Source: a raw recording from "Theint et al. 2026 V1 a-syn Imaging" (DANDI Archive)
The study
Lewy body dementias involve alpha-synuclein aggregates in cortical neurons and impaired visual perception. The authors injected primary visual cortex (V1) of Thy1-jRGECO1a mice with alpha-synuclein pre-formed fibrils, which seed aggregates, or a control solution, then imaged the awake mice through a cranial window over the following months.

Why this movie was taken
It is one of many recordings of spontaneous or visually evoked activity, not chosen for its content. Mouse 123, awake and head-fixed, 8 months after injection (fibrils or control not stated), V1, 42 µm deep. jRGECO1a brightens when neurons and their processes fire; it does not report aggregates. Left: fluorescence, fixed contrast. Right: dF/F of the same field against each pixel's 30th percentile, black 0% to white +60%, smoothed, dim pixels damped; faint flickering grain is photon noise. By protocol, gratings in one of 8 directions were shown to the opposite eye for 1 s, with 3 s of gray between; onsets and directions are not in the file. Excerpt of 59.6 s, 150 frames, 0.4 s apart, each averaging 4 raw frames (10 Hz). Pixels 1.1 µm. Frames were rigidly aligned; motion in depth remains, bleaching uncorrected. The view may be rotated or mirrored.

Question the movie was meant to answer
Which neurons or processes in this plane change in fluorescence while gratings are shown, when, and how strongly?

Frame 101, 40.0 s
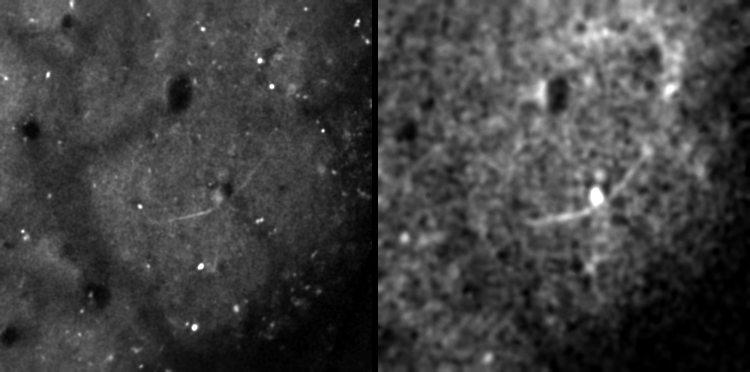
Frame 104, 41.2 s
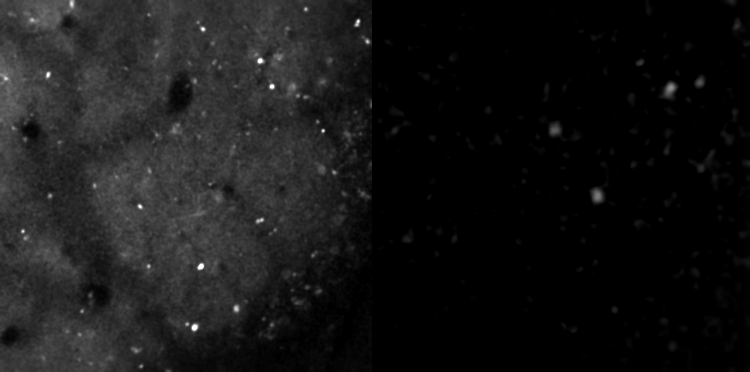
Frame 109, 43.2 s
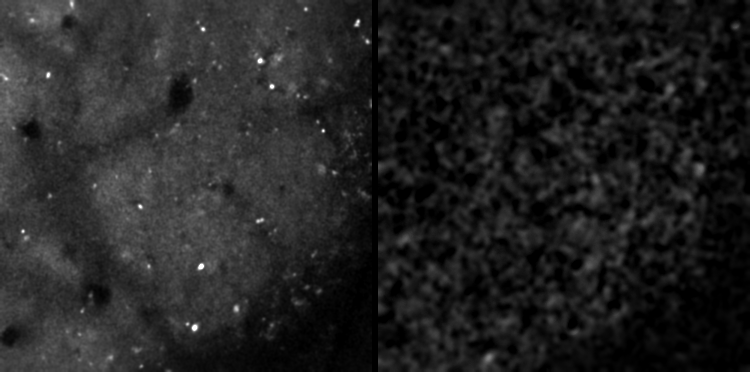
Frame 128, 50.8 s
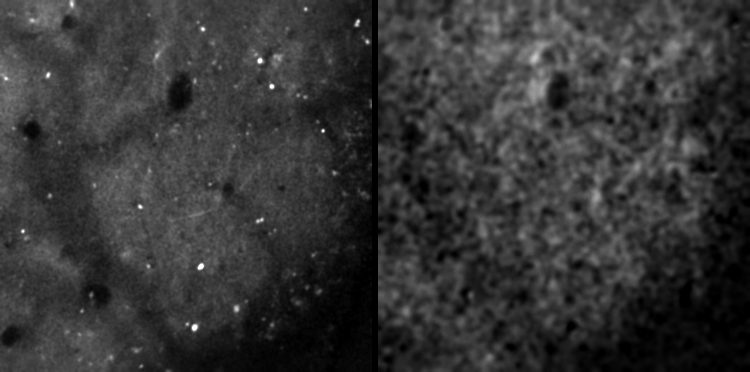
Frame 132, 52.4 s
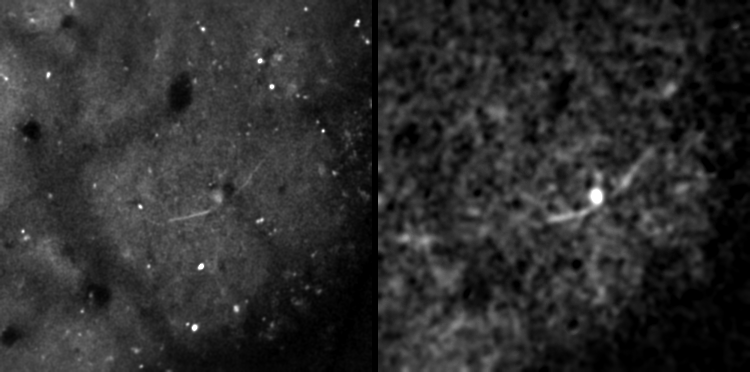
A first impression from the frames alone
One branching neuron or dendrite fires before the population and again when it is silent. Frames: body and arms emerge together at 38.8 s in quiet tissue, about 1 s before the haze is strong at 40.0 s. By the notes the structure also leads at 46.4 to 46.8 s. At 59.6 s body and one arm stay bright while the neuropil is at or below baseline. The body returns to the same place each time (0.0, 6.8, 40.0, 47.6, 52.4, 59.6 s). Knowledge: apical tufts can generate local calcium spikes, and layer 1 also holds sparse neurons with horizontal processes. Inference: this could be a local dendritic spike, a burst in one pyramidal cell, or a small layer 1 soma with horizontal dendrites, which would be unexpected for mainly pyramidal Thy1 expression. Depth motion explains a body of about 10 µm poorly, but may reveal or hide the thin arms.

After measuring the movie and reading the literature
One visually driven neuron, not an early-firing one
A single branching nerve cell near the brain surface lights up as one unit, probably on the rhythm of the visual stimuli, and starts clearly before the background glow of its neighbours in only two or three of six events.

What is untested comes first: stimulus times are not in the file, the tissue below was not imaged, and the source paper could not be read. Cause and cell type are inferred.

The structure is real and is probably one neuron. The average of its bright frames shows a body of 8.5 x 11 px with a forked left arm, a right arm and two or three thin descending branches. Against surrounding neuropil the body rises up to 85% and the arms 28-42%. Body and left arm correlate at 0.91, the two arms at 0.82. Static puncta do not change during events, so depth motion is not switching it on. The bright spot on the left arm at 21.6 s is a separate object.

The lead is not a rule. The body is clearly first in 3 of 6 events if a small early rise at 6.0 s counts, and in 2 of 6 at one fixed threshold, with the rest ties or lags. This is within chance, and cross-correlation is flat. One measure points the other way: neuropil rises after body onset more than usual (p=0.046), which shared stimulation would also give. The only 'silent' event, at 59.6 s, follows a neuropil peak and is cut off by the file's end.

Stimulus drive fits better. At a 30% threshold, 6 of 6 onsets fall at 2.4-3.2 s of the 4 s protocol cycle (p=0.001), and 4.0 s is the best of 57 periods. The same test marks 0 of 19 spots in a spontaneous movie and 20 of 87 in four other grating movies, whose neuropil also peaks at 4.0 s in 4 of 4. Against this, looser thresholds weaken it (p up to 0.054), the trace shows an equally significant 6.5 s rhythm, local neuropil reaches only p=0.056, and the spontaneous movie is from another depth and session. I put stimulus-locking at 0.75; direction tuning was not measured.

Arms and body rise in the same frame but arms fade sooner (arm/body 0.44 rising, 0.20 falling), as expected of thin processes. Nearest known is PMC6974354: V1 tuft transients are widespread and rarely branch-specific. A tuft-wide spike cannot be excluded; a branch-local one has no support. Small soma or apical branch point is unresolved: body size matches somata at 111 µm in the same mouse, two of which also light up with their processes.

Averaging and excerpting did not create the structure, but they hide lags under 0.4 s. The claim covers one cell in one minute and says nothing about alpha-synuclein, since the injection group is not stated. The finding is ordinary.

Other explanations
1. Tuft-wide dendritic spike without somatic firing. For: depth of 42 µm, arbour in the plane. Against: nothing direct; the soma below, if any, was not imaged. Branch-local spiking is opposed by same-frame onsets and correlation, and the only candidate (21.6 s) is another object. 0.12.
2. A cell that leads the population. For: 2 or 3 of 6 leads; arms' and neuropil's rise within 1.6 s of onset is larger than chance for neuropil (p=0.046, n=5), as shared stimulus drive would also give. Against: ties and lags in the rest, flat cross-correlation. 0.04.
3. Sparse layer 1 neuron with horizontal dendrites. For: soma-like size, horizontal arms. Against: Thy1 lines label mainly pyramidal cells (established knowledge; PMC6181368 counts layer 2/3 and 5 cells). 0.1, nested within 'soma'.
4. Spontaneous bursts unrelated to gratings, phase-locked by chance. For: six events, and the 6.5 s rhythm. Against: p=0.001, 4.0 s best of 57 periods, clean spontaneous control. 0.2.
5. Depth motion. Against: puncta and high-pass controls unchanged. 0.03.
6. Neuropil contamination or display scaling. Against: survives division by local neuropil. 0.02.
Rivals 1-4 are not mutually exclusive.

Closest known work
Nearest opened: PMC6974354 (passages read). Awake mouse V1 layer 5 neurons, GCaMP6: apical tuft transients are widespread and coincide with trunk and soma, about 3% are branch-specific, and somatic kinetics are slower than dendritic. Same: whole-arbour co-activity in V1, thick part slower. Differs: indicator, identified cells, several compartments. Left as new: nothing of principle, only one more example in another indicator line.
PMC6181368 (passages read): Thy1-jRGECO1a V1 neurons respond, tuned, to drifting gratings; the indicator accumulates in lysosomes (a likely source of the constant dots). Differs: anaesthetised, layer 2/3 somata.
PMC6821494 (abstract only): most dendritic transients in motor cortex coincide with global events.
PMC8643497 (passages read): alpha-synuclein-seeded mice, ROI activity; nothing on dendrites leading neuropil in the passages returned.
PMC13171287 (abstract only): neurons couple to the local population to varying degrees; macaque electrophysiology.
PMC4449271 (recalled as a population-coupling paper) could not be opened: a lead only.

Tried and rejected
Left-arm-only event at 21.6 s as branch-specific firing: a separate blob. Systematic lead: not above chance in onset offsets, time shifts or cross-correlation. One measure favoured it: neuropil rise within 1.6 s of body onset, p=0.046. Depth motion: rejected, although neuropil brightness itself correlates with image match at -0.67. Arms leading the body: lag asymmetry (0.82 at one frame of arm lead, 0.60 the other way) with same-frame onsets, so faster decay is preferred. Ring profile to prove a soma: inconclusive. Seed-correlation search for arbours finds the main one (25 px extent) and same-mouse cells at 111 µm. A first run of the phase controls returned no output and was repeated in lighter form.
Processing: 4-frame averaging, alignment and the 30th-percentile baseline cannot draw this arbour, since traces were taken from the left fluorescence panel. Averaging hides lags below 0.4 s. Excerpting 600 of 1500 raw frames cuts off the first event's start and the last event's fall. The spontaneous control also differs in depth and session, so it is not a matched control.

